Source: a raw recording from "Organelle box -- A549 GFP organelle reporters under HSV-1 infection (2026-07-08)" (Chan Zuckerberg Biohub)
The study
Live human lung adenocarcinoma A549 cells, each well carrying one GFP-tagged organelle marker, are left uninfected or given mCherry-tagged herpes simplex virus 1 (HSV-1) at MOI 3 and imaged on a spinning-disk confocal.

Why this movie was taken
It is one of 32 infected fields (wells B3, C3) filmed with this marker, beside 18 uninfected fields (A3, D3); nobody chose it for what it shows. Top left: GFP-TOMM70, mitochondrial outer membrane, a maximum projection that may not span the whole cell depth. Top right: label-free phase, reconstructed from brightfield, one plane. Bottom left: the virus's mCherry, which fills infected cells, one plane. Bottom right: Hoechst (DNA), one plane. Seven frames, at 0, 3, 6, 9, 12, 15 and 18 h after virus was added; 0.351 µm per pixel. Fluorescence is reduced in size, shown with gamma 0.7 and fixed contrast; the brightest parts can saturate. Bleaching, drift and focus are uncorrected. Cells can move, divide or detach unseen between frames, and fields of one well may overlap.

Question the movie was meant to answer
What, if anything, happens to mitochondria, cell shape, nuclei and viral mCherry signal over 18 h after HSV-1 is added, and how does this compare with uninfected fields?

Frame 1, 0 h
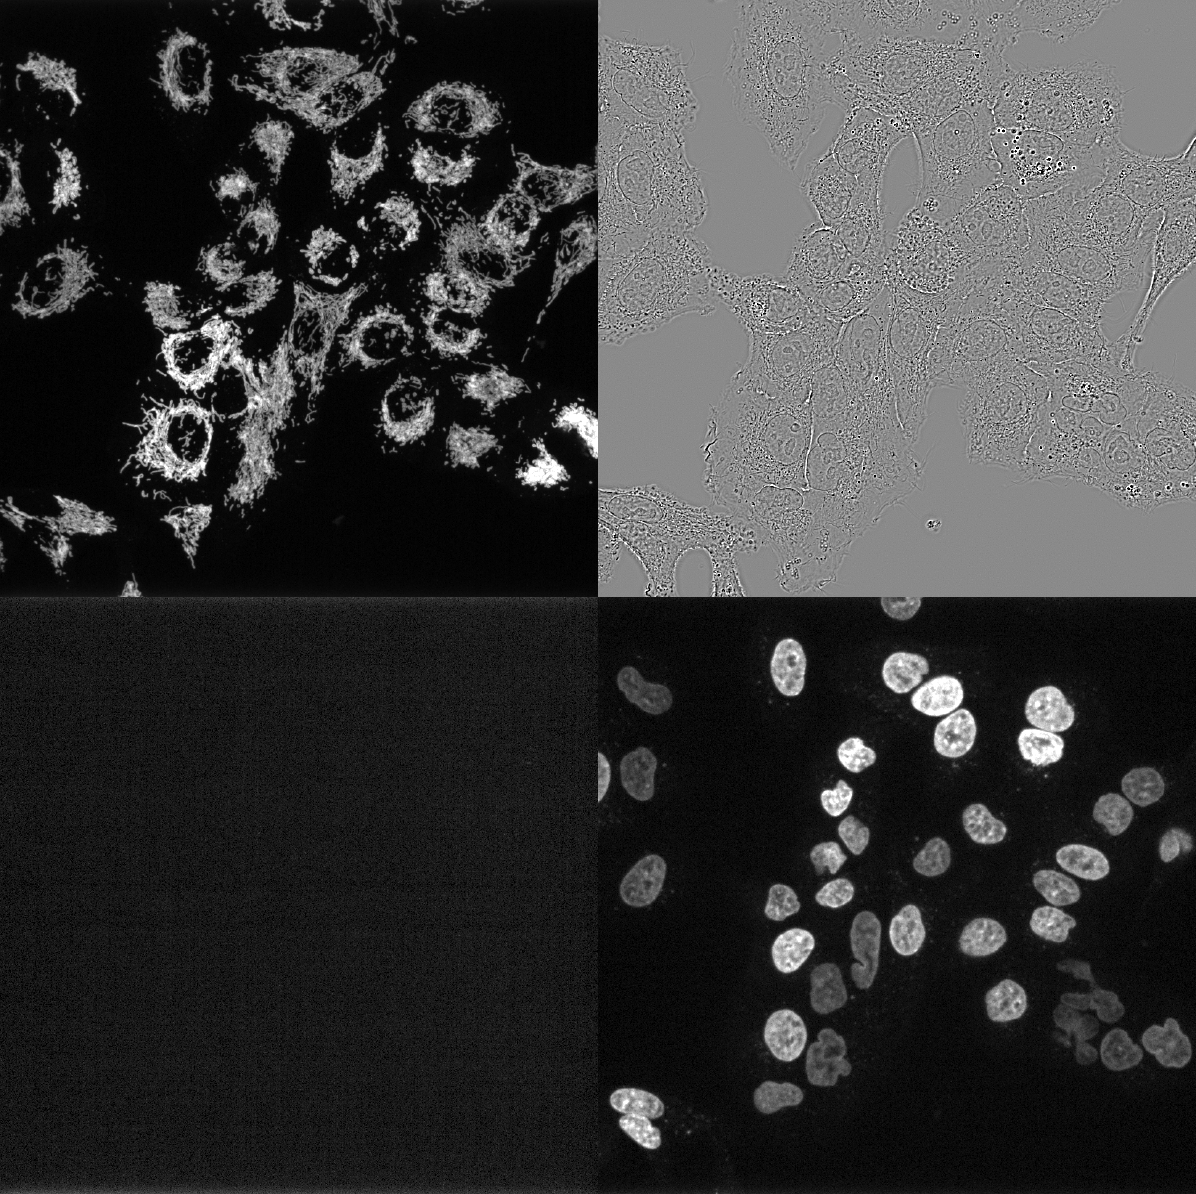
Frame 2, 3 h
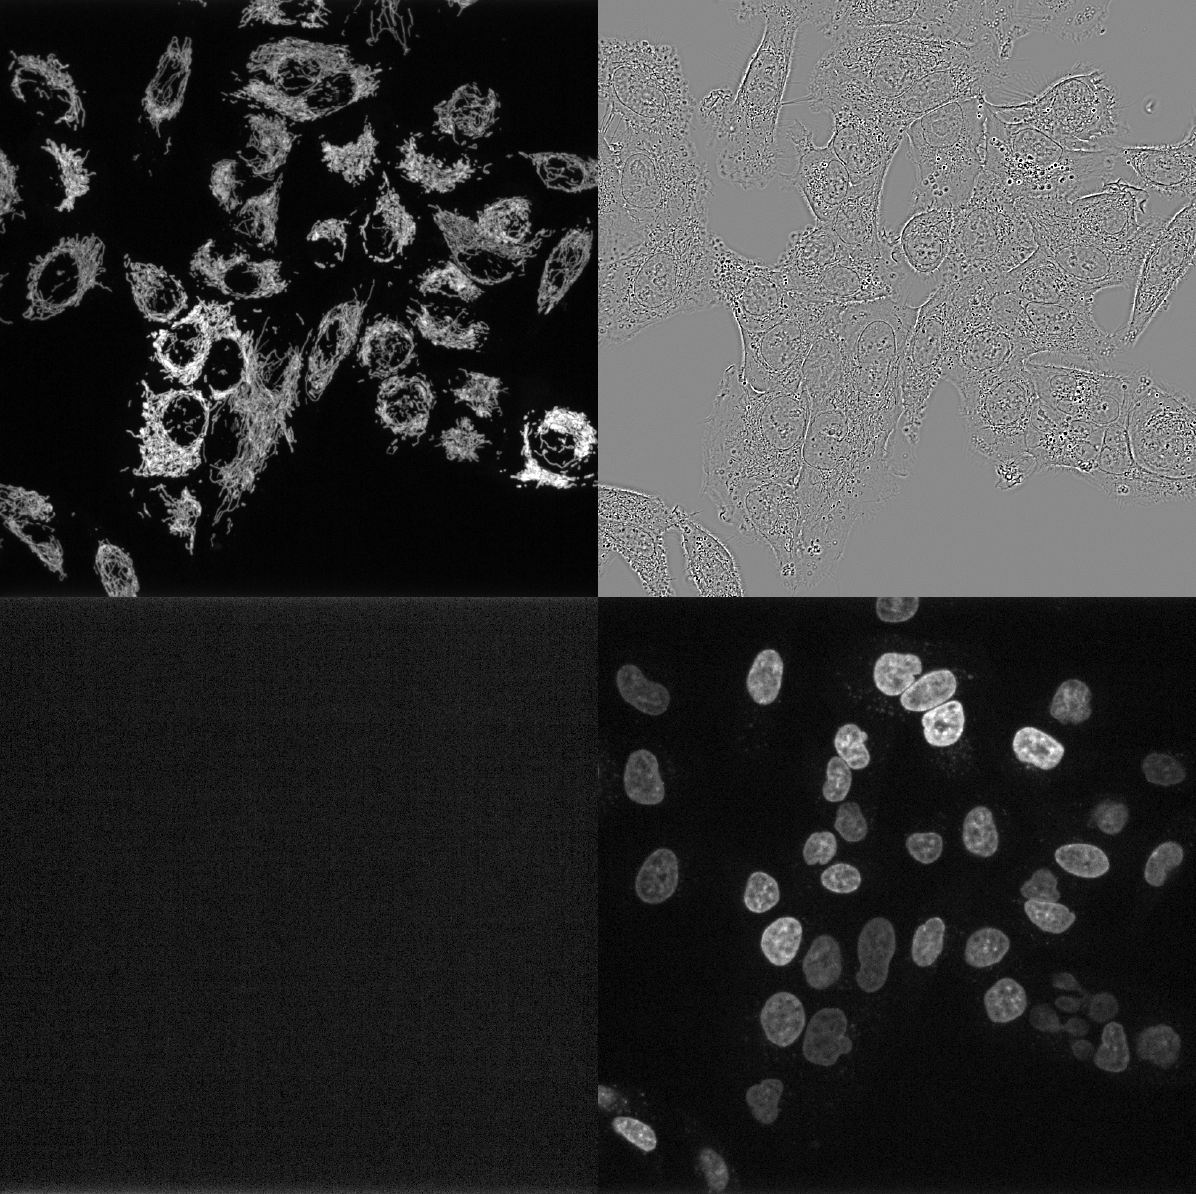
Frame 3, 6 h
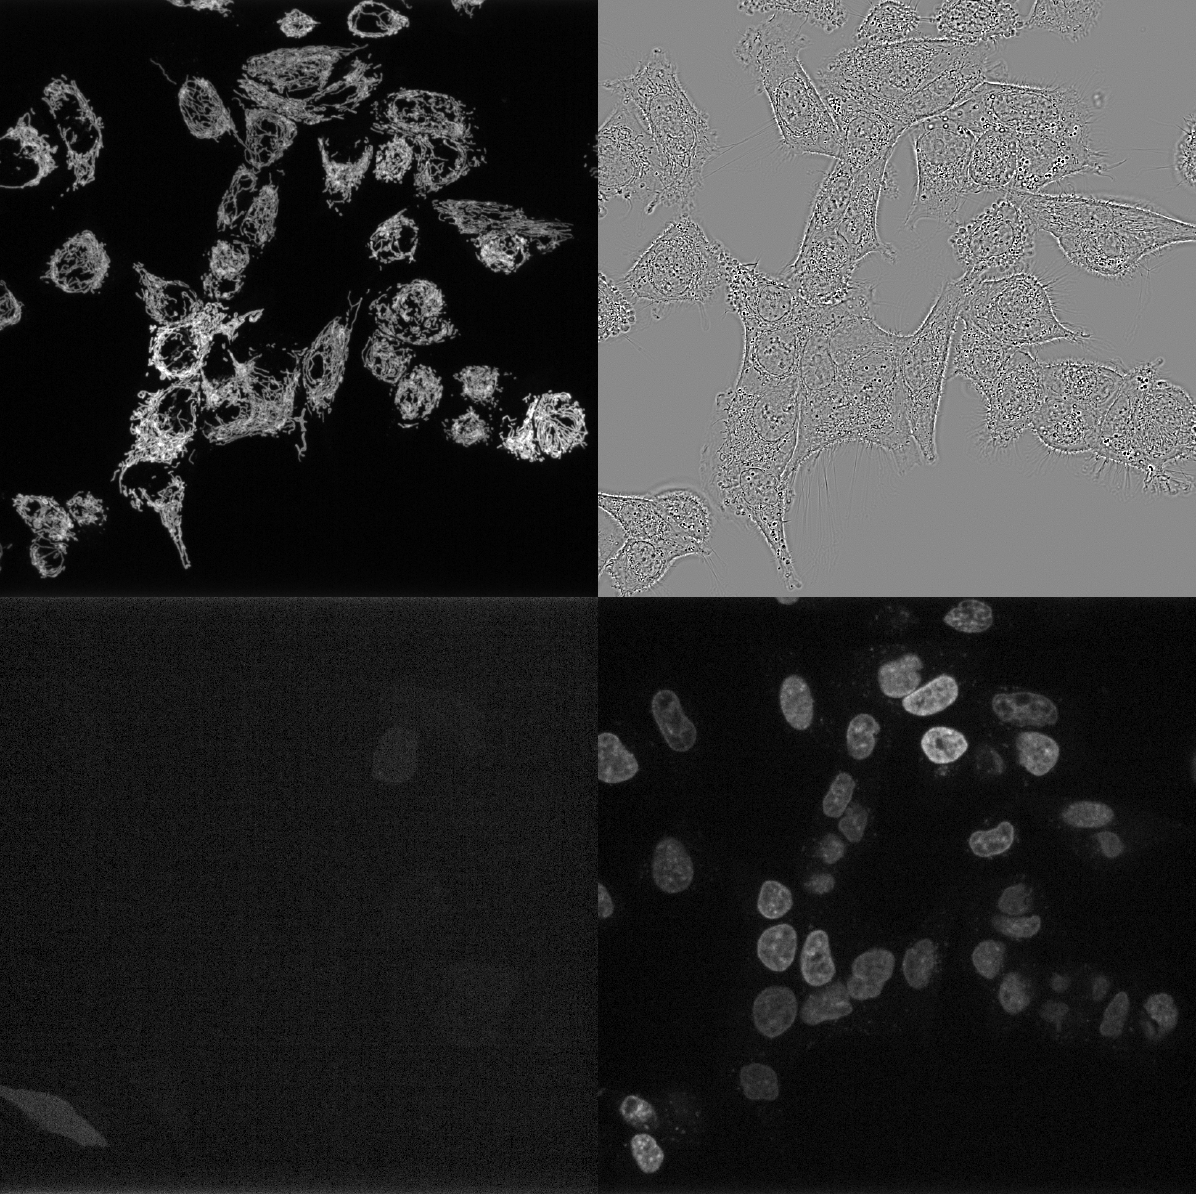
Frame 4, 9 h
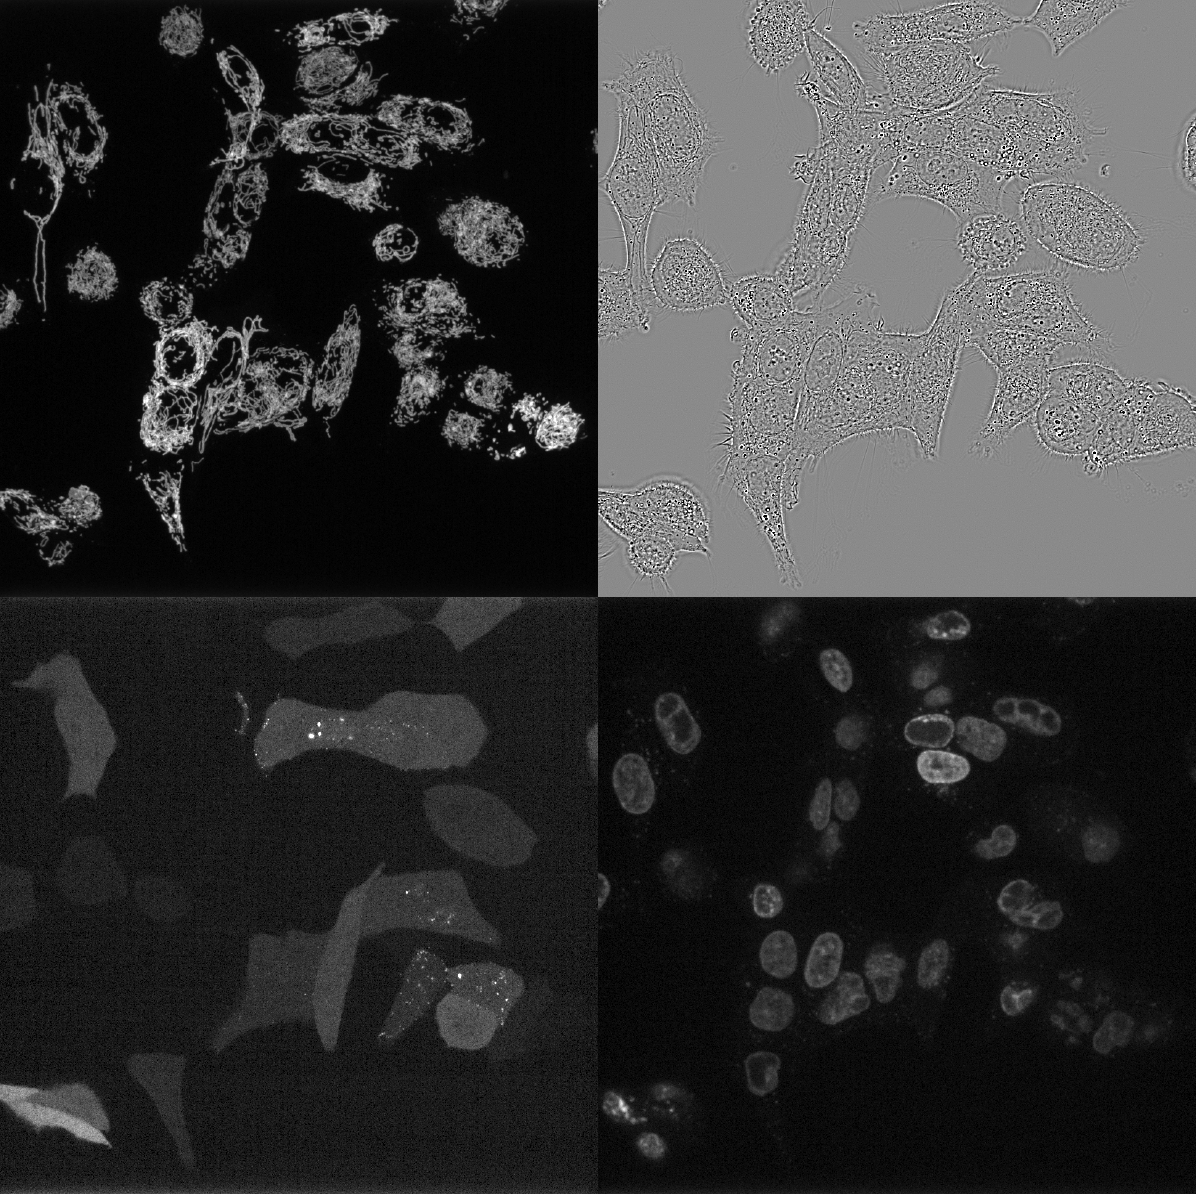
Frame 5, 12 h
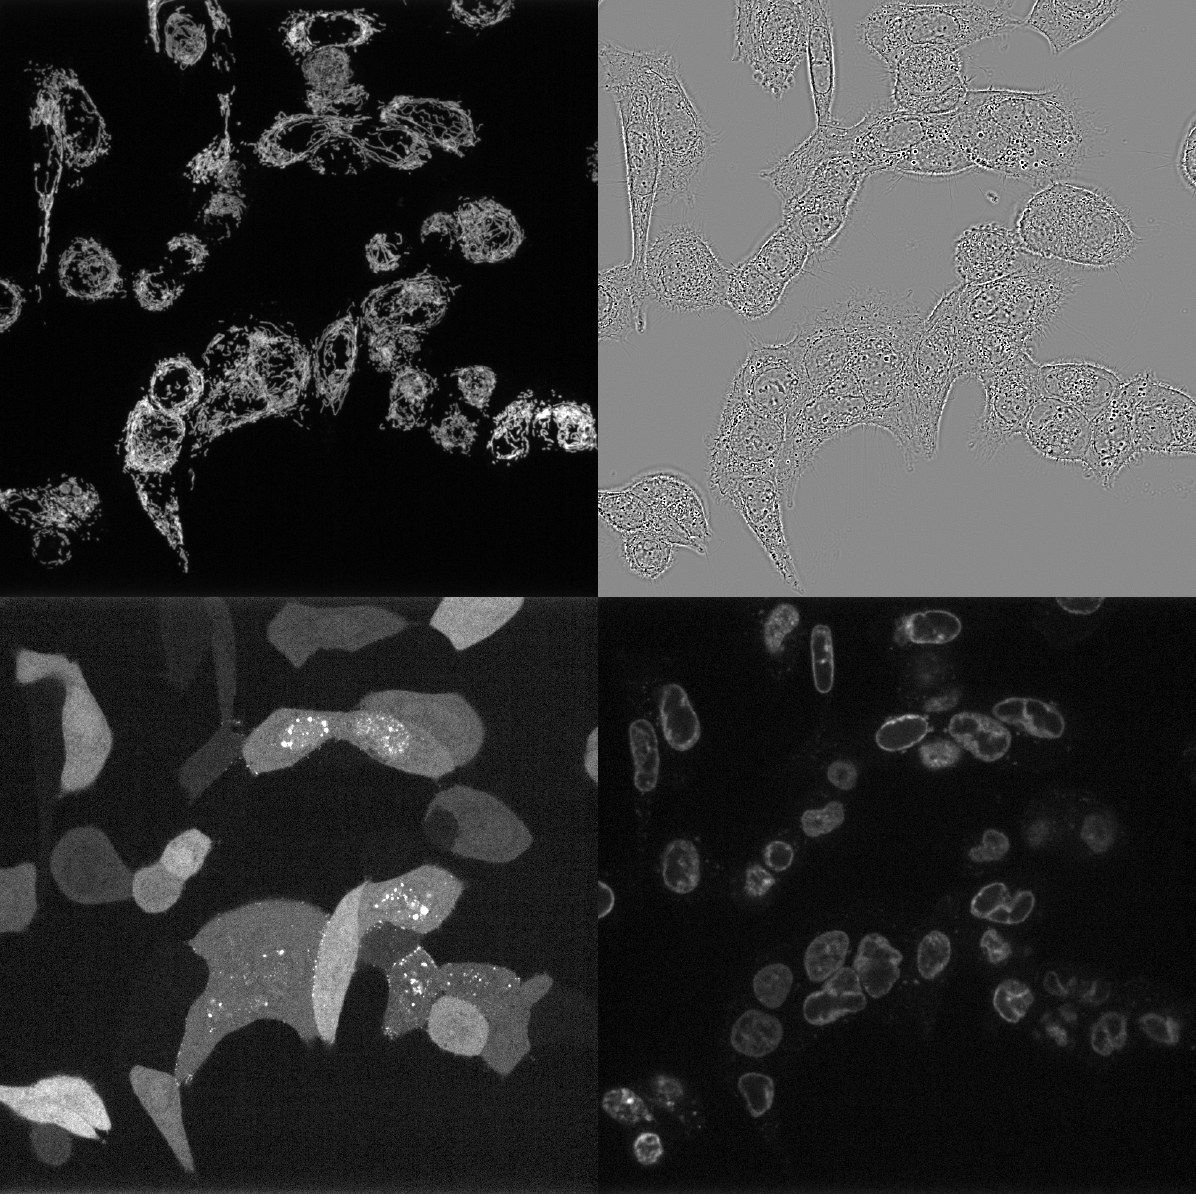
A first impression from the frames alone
Mitochondria lengthen before viral mCherry is detectable, then shorten as expression rises. Frames and earlier measurements: free ends fall from 3.7 to about 2.9 per 10 µm of tubule between 0 and 6 h, when at most two cells are clearly mCherry-positive, then rise to 4.1 at 18 h. The same fall and rise appears in three other infected fields, while two uninfected fields change little (3.4-4.0). Established knowledge: separate studies report both elongation and fragmentation in HSV-1 infection. Inference: both may be phases of one time course, with an early fusion-favouring state (entry signalling, stress-induced hyperfusion or reduced DRP1 activity) followed by late fission. The end state resembles uninfected cells, so an endpoint assay would miss the swing. Handling of the infected wells could still explain the early phase, and cell retraction changes the projection.

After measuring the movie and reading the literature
Mitochondria lengthen, then shorten, in herpes-treated cells
In 3 of 3 filmed fields of lung cells given herpes simplex virus, mitochondria appeared longer and more connected at 3–6 hours, before most cells showed the viral marker, then shorter again by 18 hours, while 0 of 3 uninfected fields did this; whether the virus itself is the cause was not tested.

The cause is untested: the record describes no mock handling, and no tracking, 3D stack or fission readout is available. What follows describes three infected and three uninfected fields.

At 0 h the infected cells resemble uninfected ones: short rods and tubules packed beside the nucleus. By 3–6 h many hold long, smooth threads, some arching over the nucleus; by 18 h they contain short, separate pieces. Uninfected cells do not pass through this state. Free ends per 10 µm fall and rise in 3 of 3 infected fields (main: 4.64, 3.65, 4.36 at 0, 6, 18 h) and in 0 of 3 uninfected ones. Connected pieces grow and shrink in parallel. The dip survives changes of threshold, brightness, noise and blur.

The images are maximum projections, and this matters. Cells retract by 6 h, and the fall is largest over nuclei; in 2 of 3 infected fields mitochondria already lie more over the nucleus at 3 h. Projection could therefore produce part of the effect. It is unlikely to produce all of it: at 3 h cell area has not dropped, all three fields fall away from nuclei, and one falls without any shift over the nucleus. After adjustment for packing and brightness the 3 h fall exceeds every control in 3 of 3 fields. At 6 h one infected field is hardly distinct from control drift, and the late rise is clear in 1 of 3.

Other results count against a simple length reading. Isolated tubules are clearly longer at 6 h in only one field. Tests of overlap disagree: overlay of real images raises free ends, crowding in simulation lowers them. A hole-punch control failed, although simulated tubules order correctly by length. Controls also grow confluent while infected fields do not. Early lengthening is thus better supported than late shortening.

In the main field mCherry is not visible at 3 h and clear in about two cells at 6 h. Lengthening precedes visible reporter, not necessarily viral gene expression. Within fields, shortening does not track mCherry before 18 h. The end state is a return towards control.

The nearest paper, PMC11045090, reports HSV-1 elongation at 4–12 h and cites late fragmentation. PMC8609356 and PMC13585023 describe fragmentation and blocked fusion. What remains new is the live reversal within the same fields and its early start in A549. It is a new case of a known kind; mock and inactivated-virus wells filmed at short intervals would decide it.

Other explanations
1) Handling of the infected wells: not excluded; no mock description, and condition is confounded with well (2 v 2). About 25% as sole cause of the early phase. 
2) Retraction, rounding and movement of mitochondria over the nucleus in a maximum projection: contributes. The fall is largest over nuclei (main 5.55→3.76), area falls by 6 h, and the over-nucleus share rises by 3 h in 2 of 3 fields. Against as sole cause: the third field (B_3_1) falls at 3 h without that rise or area loss, and all 3 fall off nuclei at 3 h. About 15–20%. 
3) Change in local packing that alters tracing: local skeleton density rises only in infected fields; adjustment leaves 73%, 84% and 34% of the 0→6 h fall, the last no clearer than control drift. Overlap tests conflict. Partial contributor. 
4) Bleaching, noise, saturation, focus: brightness matching and blur keep the dip and controls fade similarly. Under 5%. 
5) Changing cell population: infected nuclei counts are roughly stable but controls nearly double and become confluent (e.g. 38→70), so controls are not matched for density late on. Cells were not tracked. About 5–10%.

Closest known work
PMC11045090 (opened, passages) is nearest: HSV-1 in MEF, elongated mitochondria at 4 and increasingly 8 hpi by cryo-SXT; SBF-SEM length 2.0 µm uninfected, 2.8 at 8 h, 2.9 at 12 h; Discussion cites earlier work for fragmentation after 18 h. Same: elongation, then late fragmentation. Differs: separate fixed or frozen samples, mouse cells, elongation still present at 12 h. What is left as new: the reversal seen in repeated live imaging of the same fields, and an early start at 3 h in A549. 
PMC9262197 (opened, passages): HSV-1 in U2OS, elongated and branched mitochondria; no late reversal in the passages read. 
PMC7948757 (opened, passages): HFF, TOM20, 3.5–9.5 h; elongated networks with Golgi fragmentation; suggests RIG-I/MAVS. 
PMC8609356 (opened, passages): HSV-1 fragments mitochondria in THP-1; discusses hyperfusion in mouse cells and model dependence. 
PMC13585023 (opened, passages): preprint; OPA1 cleavage, MFN2 loss, fusion inhibited, Drp1/Fis1 unchanged; morphology at 16 h. Fits the late phase. 
PMC11369692 (opened, passages): live HSV-1/MEF imaging of calcium and ROS; no length series in the passages read. 
PMC9414512 (opened, passages): EHV-1 neurons, fission from 2 h, the opposite early direction. 
PMC9366835 (opened, passages): mainly HCMV, fragmentation by 48 h. 
PMC7920353 (abstract only): influenza elongates mitochondria with DRP1 relocated.

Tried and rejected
Imaging artefact (threshold, brightness, noise, blur): rejected, dip remains. Retraction as the starting cause: rejected for 3 h by area, though movement over nuclei has begun in 2 of 3 fields. Claim that overlap cannot lower free ends: withdrawn, since overlay and simulation disagree. Hole-punch positive control: failed. Cell-by-cell dependence on mCherry: not shown. Fragmentation beyond control at 18 h: not supported. Longer isolated tubules at 6 h: clear in 1 of 3 fields. My earlier statement that half to two thirds of the swing survives adjustment is corrected to 73%, 84% and 34%, with two controls drifting by -0.16 and -0.22.

